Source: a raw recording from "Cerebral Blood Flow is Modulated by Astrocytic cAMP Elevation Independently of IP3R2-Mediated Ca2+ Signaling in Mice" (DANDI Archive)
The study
The authors ask whether raising cAMP in mouse cortical astrocytes changes blood vessel diameter, and whether this needs calcium release through IP3R2. bPAC, a bacterial enzyme that makes cAMP under blue light, is expressed in astrocytes by AAV.

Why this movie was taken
It is one of many recordings of bPAC and control mice given a blue-light pulse; it was not selected for its content and may be uneventful. Female, 12 weeks, ketamine-xylazine anaesthesia; somatosensory cortex from above, one-photon macroscope. The strain field names an Itpr2 mutant line, but whether this animal is a knockout is not stated. Albumin-mScarlet labels plasma, so surface vessels are bright; astrocytes, cAMP and calcium are not shown. Left: fluorescence. Right: smoothed change from the first 18 s, -5% (black) to +5% (white). Paired bright wall lines mean widening, paired dark lines narrowing, one of each movement. Blue light: 18.9-19.9 s; its camera leak can dim all vessels. The clip covers 0-119.2 s, 0.8 s per frame (four raw frames averaged), from the middle of a longer recording. Sideways shifts were corrected and broad brightness changes divided out. Scale not recorded.

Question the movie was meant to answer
Does vessel diameter change after the blue-light pulse and, if so, in which vessels, in which direction and when?

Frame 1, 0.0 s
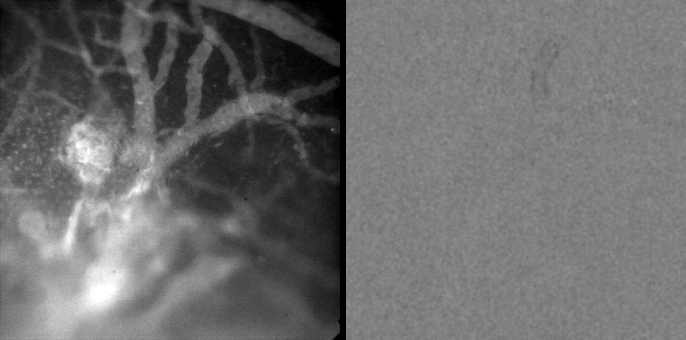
The pial vessels over somatosensory cortex are at rest, carrying plasma labelled with albumin-mScarlet, so the bright columns show the vessel lumens. Broad trunks and finer branches converge toward the middle of the field. The widest are probably veins, but form alone cannot settle this without flow direction. Arteries are ringed by contractile smooth muscle, whose tone sets their diameter and therefore local blood flow; veins are thinner-walled and more passive. Astrocytes, unseen here, wrap endfeet around penetrating vessels and capillaries and line the brain surface beneath the pial ones. This is listed as a bPAC recording, so the blue pulse should raise astrocytic cAMP, testing whether that signal reaches smooth muscle and whether IP3R2 calcium release is required.

Before the pulse, nearly every vessel sits close to its baseline calibre, as the flat change map shows. One upright, uneven-walled vessel carries faint paired dark edges and is almost 2% narrower than its own 18 s average. One end is blunt, beside a narrower vessel; the other meets the oblique trunk. A lumen away from its average hints at contractile tone, as in an arteriole, but if it truly joins that trunk and the trunk is a vein, it would be a venule. Vessels in the blurred lower half, and around the intense patch of plasma signal, lie out of focus or under scattering tissue, so small diameter changes could be missed there.

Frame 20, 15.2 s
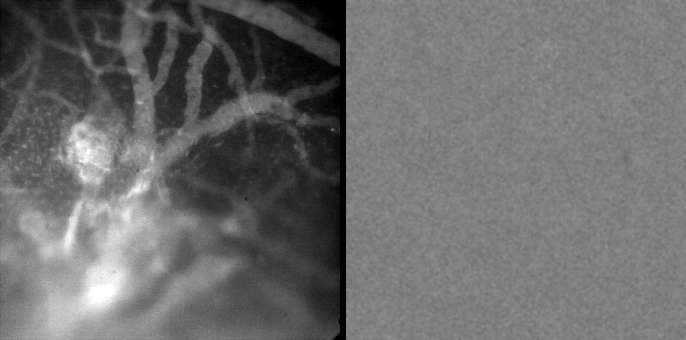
The uneven-walled vessel relaxes steadily across this interval, while the rest of the sharply focused pial network keeps its resting calibre. Its paired dark edges are fainter at 2.4 s and hard to see by about 4.8 s; its lumen, almost 2% narrow at the start, passes its own average between about 6 and 10 s and is roughly 1% wide by 13-15 s, both walls moving outward. Smooth muscle losing tone at this slow, even pace would do this, which supports the arteriole reading without proving it.

No second narrowing follows by 15.2 s, so this is a one-way drift rather than a vasomotion rhythm, although a slower cycle could outlast the interval. A faint dark mark near the fine beaded branch on the far side of the field is single, unpaired and barely above noise, so I do not count it as constriction.

The blue light has not yet come on, so none of this can reflect bPAC-made cAMP. The other vessels give a quiet baseline, but this one is already on a slope against which any later change must be judged.

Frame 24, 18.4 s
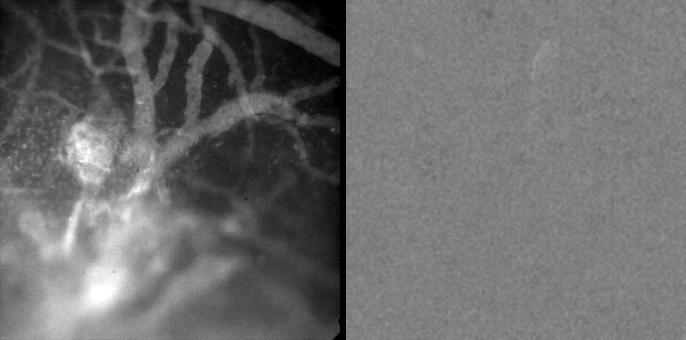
The uneven-walled vessel has relaxed a little further, so the half nearer its blunt end is now about 1.5-2% wider than its own average while its neighbours hold their calibre. Faint bright edges appear on both walls at 16.0 s, fade almost to noise at 16.8 s and return by 17.6 s. At 18.4 s the brightening is clearest along one wall and around the blunt end. No matching dark edge lies opposite, and over 16.0-18.4 s both walls have moved outward together, which argues against a simple sideways shift.

The vessel began narrow, passed through its average and is now slightly wide, so a slow loss of smooth-muscle tone fits better than a rhythm. A lumen this changeable suits an arteriole more than a passive vein. The widening has run at a nearly constant rate, about 0.2% per second, through the whole pre-pulse period, so bPAC-made cAMP cannot have caused it. Any later dilation here must exceed or outpace this existing drift before it can be credited to the pulse.

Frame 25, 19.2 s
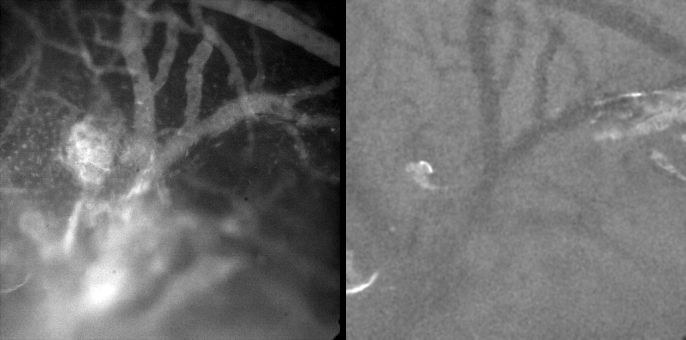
The blue pulse is now on, so astrocytes carrying bPAC should be starting to convert ATP to cAMP. No vessel response can be read yet. The main upright trunk, the uneven-walled vessel, the oblique trunk and the large vessel at the far corner all darken together across their whole lumens, by only 0.5-0.8%, without the paired wall lines that narrowing would give. Such a simultaneous change in vessels of different type and size, within one 0.8 s frame, fits stray blue light diluting the plasma signal's contrast, not smooth muscle contracting or plasma leaving. The sharp bright arcs and streaks that appear with it are probably reflected light, not dilation or leaking albumin.

The earlier slight widening of the uneven-walled vessel is masked here. Any effect of astrocytic cAMP on smooth muscle would need further signalling steps, probably taking seconds, so the informative test starts once the light goes off.

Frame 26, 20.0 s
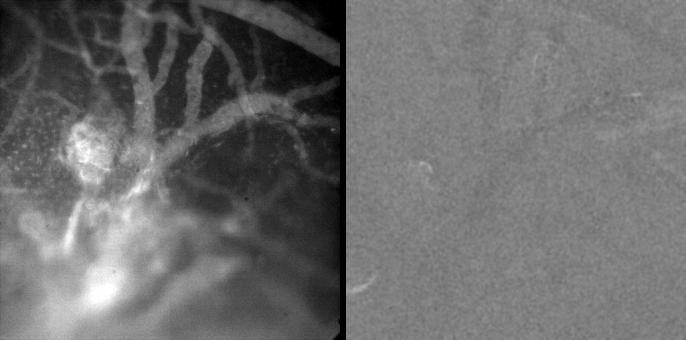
The pial vessels come out of the blue pulse at essentially the calibre they had before it, so smooth muscle has not visibly responded within this first second. The darkening across all the lumens mostly lifts within one 0.8 s frame. Trunks of different size and type would not lose and regain plasma together that fast, which supports the stray-light explanation. The reflected arcs and a trace of the dimming linger, so this averaged frame probably still includes the tail of the pulse.

With the masking mostly gone, the uneven-walled vessel again shows faint bright edges near its blunt end, clearer on one side. It is therefore probably still slightly wider than its average, much as it was at 18.4 s. That continues the relaxation begun before the light and is not evidence of a cAMP effect. The cAMP that bPAC made during the pulse may outlast it, but any signal from astrocytes to the vessel wall has yet to show.

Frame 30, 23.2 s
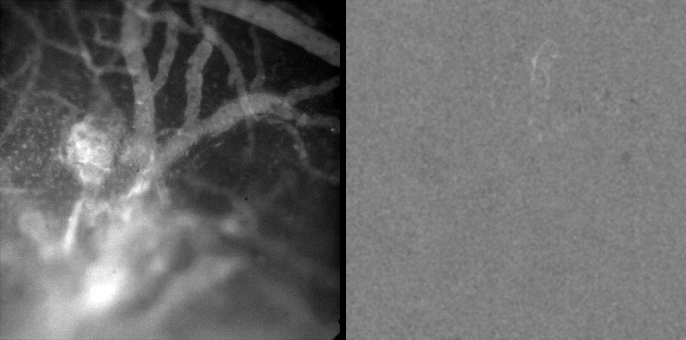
The uneven-walled vessel keeps widening after the pulse, and now shows it along both walls, so its smooth muscle is probably still losing tone. Paired bright edges are present in every frame from 20.8 s. By 23.2 s its blunt half is about 2-4% wider than average, and the part nearer the oblique trunk begins to widen too, by about 1%. This is a convincing small dilation, and its size favours an arteriole over a passive vein.

The cause stays open. The widening began before the light and its pace has not clearly changed: it is no faster at the blunt end and only marginally, within noise, further along. Continuing spontaneous relaxation explains it as well as an early astrocytic cAMP signal does. Blue light alone can also relax arteriolar smooth muscle under ketamine-xylazine, without astrocyte excitation [PMC5290324], so a bPAC-free control would be needed.

The main upright trunk, oblique trunk and corner vessel hold their calibre, as expected if they are passive veins. Faint specks around the far crossing are unpaired and near noise, so I do not read them as constriction.

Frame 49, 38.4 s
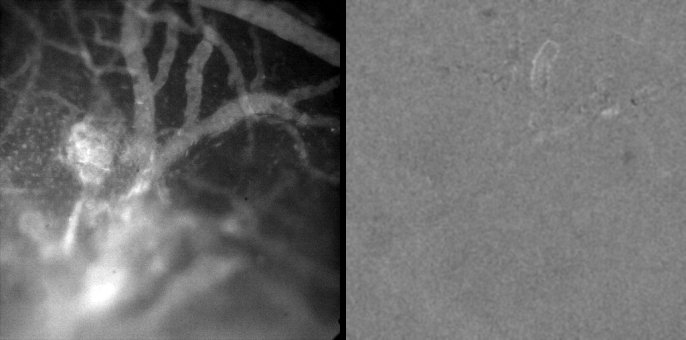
The uneven-walled vessel stays dilated through 38.4 s, so its smooth muscle is probably holding a lower tone rather than contracting again. The fast rise ends near 25 s; the blunt end then still widens very slowly, to about 3.5%, and bright edges trace it more completely by 33.6 s. The next stretch holds near 4.5-5%, and the part toward the oblique trunk near 2%. More than 12 s without reversal argues against fast vasomotion of about 10 s period, but not against slow drift.

The dilation is no longer confined to this vessel. From about 30 s the large corner vessel begins to widen, by roughly 1%, with both walls edging outward, and the main upright trunk's mid-part widens by about half as much. If they are veins, extra inflow from relaxed arterioles could be distending them passively. Lasting astrocytic cAMP could sustain all this, yet the pre-pulse start in the uneven-walled vessel leaves that unproven.

Also from about 30 s, a bright patch grows along one margin of the oblique trunk near the far crossing. With no matching opposite edge, this is not convincing venous dilation; shifting plasma-rich streams or slight tissue movement is likelier. The nearby dark mark is now persistent but still unpaired.

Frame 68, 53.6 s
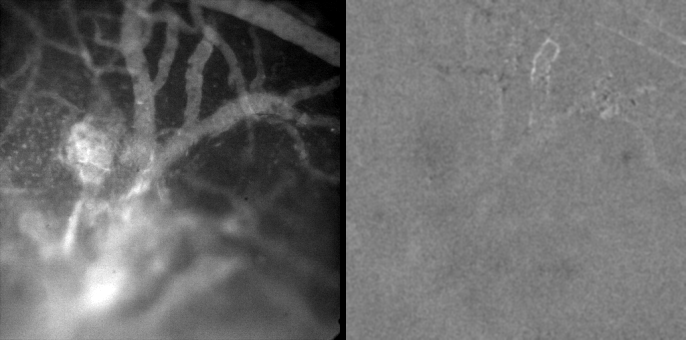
The large corner vessel goes on widening and is now about 1.5% above its baseline. Both walls carry bright lines, one fainter than the other, paired by 51.2 s and still present at 53.6 s. The main upright trunk's mid-part is wider by a similar 1-1.5%; only one wall has moved while the other has stayed put, so this is not a sideways shift of the whole vessel. If both are veins, extra inflow from relaxed arterioles could be distending them passively, though their type is unknown and slight focus drift remains a weak alternative for so small a change.

The uneven-walled vessel stays wide, and its blunt end still creeps outward, now past 4%, while the part toward the oblique trunk holds near 2%. Its muscle is therefore still losing tone slowly rather than spreading the relaxation along its length. Mixed bright and dark specks increase at the far crossing, where slight tissue movement could explain them. A faint streak along the fine beaded branch could be more plasma or slight widening. The side branch joining the main trunk begins to thin where it enters, by about 2%, with no secure change further up.

A slow spread more than 10 s after the pulse would suit a lasting cAMP signal, but also drift in tone or blood pressure under anaesthesia.

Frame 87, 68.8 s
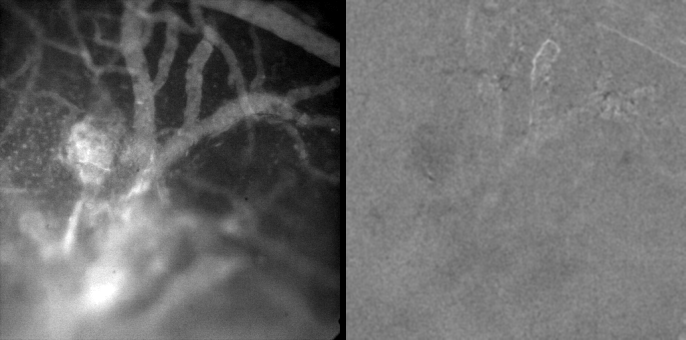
The uneven-walled vessel remains dilated almost 50 s after the pulse, so its smooth muscle is still holding a lower tone. Its blunt end is widest so far, a little over 5%, while the stretch below holds near 5% and the part toward the oblique trunk near 2%. The wall marks there flicker and by 68.8 s favour one wall, but the width itself has not fallen.

The large corner vessel also keeps its widening, now about 2%. One wall is marked strongly and the other only faintly, at times almost absent in single frames, yet both stay displaced outward, as in a real distension rather than a shift. The main upright trunk stays about 1% wider, through movement of one wall only.

A dark line persists along a fine side branch of that trunk. Its width has not measurably changed, so a slightly dimmer or defocused lumen is likelier than constriction. The larger branch on the trunk's other side is about 3% narrower where it enters, with only about 1% narrowing further up; in a spot where vessels overlap, displacement could contribute. The diffuse darkening over the intense plasma patch lacks wall edges, so it does not show constriction.

A sustained state in several vessels suits either lasting cAMP or a shift in tone or pressure.

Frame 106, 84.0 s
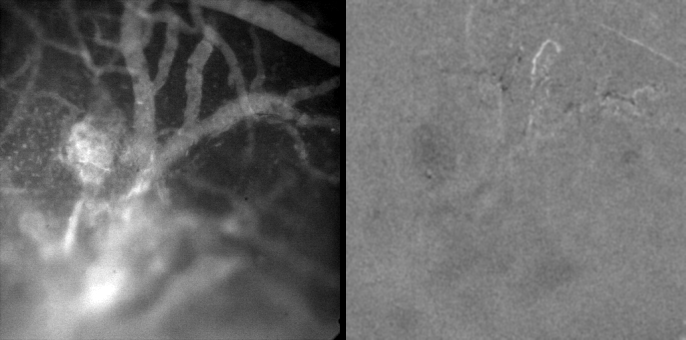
The uneven-walled vessel reaches its greatest width at the blunt end at about 80 s, some 5.5% above average, and then stops widening, so its smooth muscle has probably lost about as much tone as it will in this clip. The stretch below has already eased, from about 5% to 4%. The marks grow lopsided because the vessel has also moved slightly toward its brighter wall; the weakening opposite wall therefore reflects both that shift and the first hint of returning tone.

The large corner vessel keeps its widening of almost 2%. One wall is marked clearly and the other only faintly, but both remain outward of baseline, so distension still fits better than movement. The main upright trunk is still close to 1% wider along its mid-part, though this is starting to fade. At the far crossing, neighbouring bright and dark lines become more continuous, which fits local displacement better than a diameter change. The branch joining the main trunk is about 4% narrower where it enters, but only about 1% further up.

One probable arteriole, already relaxing before the light, followed by slight distension of larger vessels remains weak evidence for astrocytic cAMP, because altered inflow or pressure from any cause would look the same.

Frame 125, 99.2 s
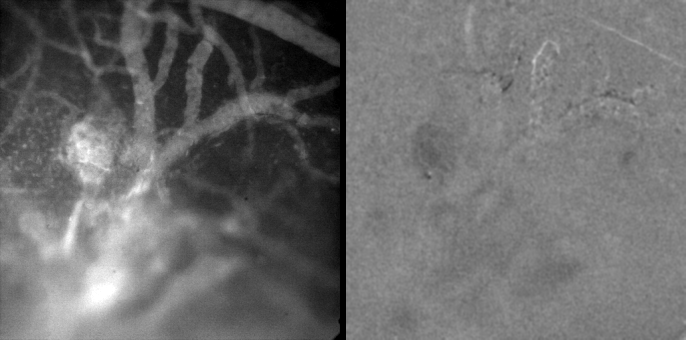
The uneven-walled vessel is now partly regaining tone almost 80 s after the pulse. Its blunt half has narrowed from its peak of about 5.5% to about 3.5-4.5% above average, and the part toward the oblique trunk from about 2% to 1.4%. It is still wider than at any time before the light. The marked wall and blunt end stay bright while the opposite wall is weak and broken, because the vessel has shifted slightly as well as narrowed; the bright marks alone hide this early recovery.

The large corner vessel keeps its widening of about 2%, with one wall much plainer than the other. The main upright trunk's mid-part has lost more than half of its slight widening. The recovery is thus uneven, as expected if arteriolar tone returns before a large vein empties, although that sequence is a guess.

The oblique trunk gains a longer dark line on one margin, with speckled brightening toward the other, the signature of displacement rather than a calibre change. The branch entering the main trunk narrows further, by about 5-6% at its mouth and nearly 2% further up; slight narrowing and local defocus or displacement remain hard to separate there.

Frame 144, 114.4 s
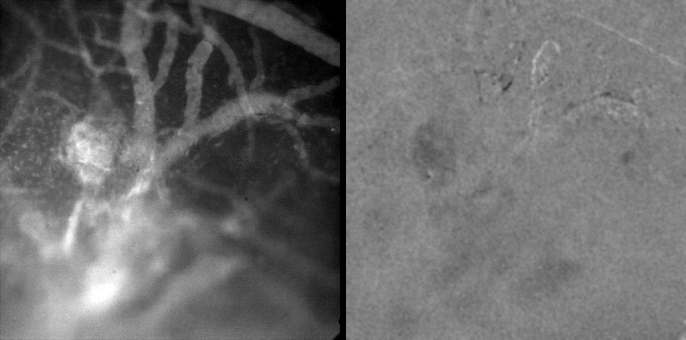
The uneven-walled vessel continues its slow recovery, about 95 s after the pulse, so its smooth muscle is probably regaining tone. Its blunt half is about 3% wider than average, down from a peak above 5%, and the part toward the oblique trunk is back within 0.5% of baseline. The bright end and dominant wall persist because the vessel has shifted slightly, not because the dilation is unchanged.

The main upright trunk's mid-part has lost its earlier 1-1.5% widening and is back at about its resting calibre. From about 107 s a short dark line builds along one wall and persists at 114.4 s. It faces older dark marks at the mouth of the joining branch, but the trunk's overall width there is not measurably below baseline, so displacement or a very local change is likelier than real narrowing. That branch itself is about 8% narrower at its mouth and close to 3% narrower further up, where both walls have edged inward; this could be slight constriction or passive emptying, with defocus still possible. The fine side branch's dark line flickers and is weaker at the end.

The oblique trunk keeps its displacement pattern. The corner vessel remains about 1.7% wide, so the larger vessels do not return together.

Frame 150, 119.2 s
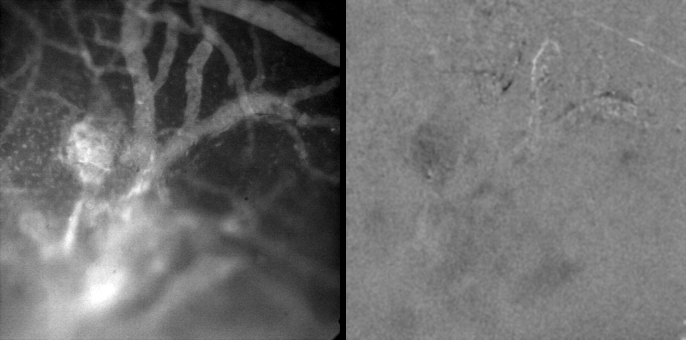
The uneven-walled vessel ends the clip only partly dilated, almost 100 s after the pulse. Its blunt half remains about 3% wider than its early average, down from about 5.5%, and the part toward the oblique trunk is back at baseline, so its smooth muscle has probably regained some tone. Its bright end and dominant wall persist, while the opposite wall remains weak and broken.

The large corner vessel is still about 1.4% wide. The main upright trunk is at its resting calibre; the dark line at the mouth of the joining branch stays sharp, and that branch is close to 3% narrower along its length and more at its mouth, where displacement or defocus may exaggerate the change. The fine side branch's dark line, weaker at 114.4 s, is longer again, so it fluctuates without showing sustained constriction. The oblique trunk keeps its displacement-like pattern.

Overall, one probable arteriole dilated by about 5%, beginning before the light, and partly recovered, while the corner vessel and, more briefly, the main trunk widened by 1-2% from about 30 s. Astrocytic cAMP could have contributed, but spontaneous loss of tone, followed by passive distension, explains this as well. With the Itpr2 genotype unstated and no control vessel here, this recording cannot test the need for IP3R2.

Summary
Pial arteries set local blood flow through smooth-muscle tone, whereas veins follow pressure more passively. Astrocytes, unseen here, could influence that tone when blue light makes bPAC raise their cAMP. Labelled plasma showed the lumens. One uneven-walled vessel, probably an arteriole, although its far end meets the oblique trunk, began almost 2% narrow (0 s), passed its average at about 6-10 s and was 1.5-2% wide by 16-18.4 s, all before the light. During the pulse (19.2 s) all large lumens dimmed together and had mostly recovered by 20.0 s, which fits camera leak rather than constriction. The vessel widened on along both walls, to about 5.5% at its blunt end by 80 s, then partly recovered, to about 3% at 119.2 s, with its other end back at baseline. From about 30 s the large corner vessel widened slowly, reaching about 2% at 64 s and 1.4% at the end; the main trunk's mid-part widened 1-1.5% (40-70 s) and returned by about 110 s. A branch of that trunk grew slightly narrower from about 50 s. The oblique trunk's marks fit displacement.

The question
The movie answers this partly. After the pulse, one probable arteriole is wider than its baseline: paired wall lines appear from 20.8 s, are convincing by 23.2 s, peak between about 60 and 80 s and are smaller by 119.2 s. The corner vessel and, briefly, the main trunk widen by 1-2%, starting some 10 s after the light, perhaps as passive distension. Only one side branch may narrow, by about 3% and more at its mouth. The 0 and 18.4 s frames show that the arteriole's relaxation began before the light, and its pace did not clearly change with the pulse, so the timing does not establish a light effect. Another recording from the same mouse is more suggestive: a smooth trunk dilates by 6-7% about 14 s after the pulse, but it dilates again later without light, so spontaneous rhythm matters there too. Blue light alone can relax arterioles under this anaesthesia [PMC5290324]. With the Itpr2 genotype unstated, the movie cannot test the need for IP3R2.

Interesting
1. The probable arteriole dilates by about 5% toward its blunt end but only about 2% toward the oblique trunk, which also recovers first. Smooth muscle may differ in tone or coupling along the vessel. The difference is fairly secure, its cause unknown. Test: measure diameter at several levels over repeated trials, with smooth muscle labelled and flow direction recorded.

2. The corner vessel and main trunk widen slowly after the arteriole has already dilated. Veins filling passively from extra inflow would give this order, as would a slow rise in blood pressure or carbon dioxide under anaesthesia. The widening is small, with moderate confidence. Test: record longer, with and without light, while monitoring flow, blood pressure and breathing.

3. Small plasma-bright spots pepper the tissue beside the intense patch throughout. They could be capillaries seen end-on, or macrophages that took up leaked albumin; the patch itself could be leakage or a superficial vessel. The spots are clear, their identity is not. Test: take a two-photon depth stack with a macrophage marker, and inject a second plasma dye just before imaging: capillaries should fill at once, whereas cells should not.

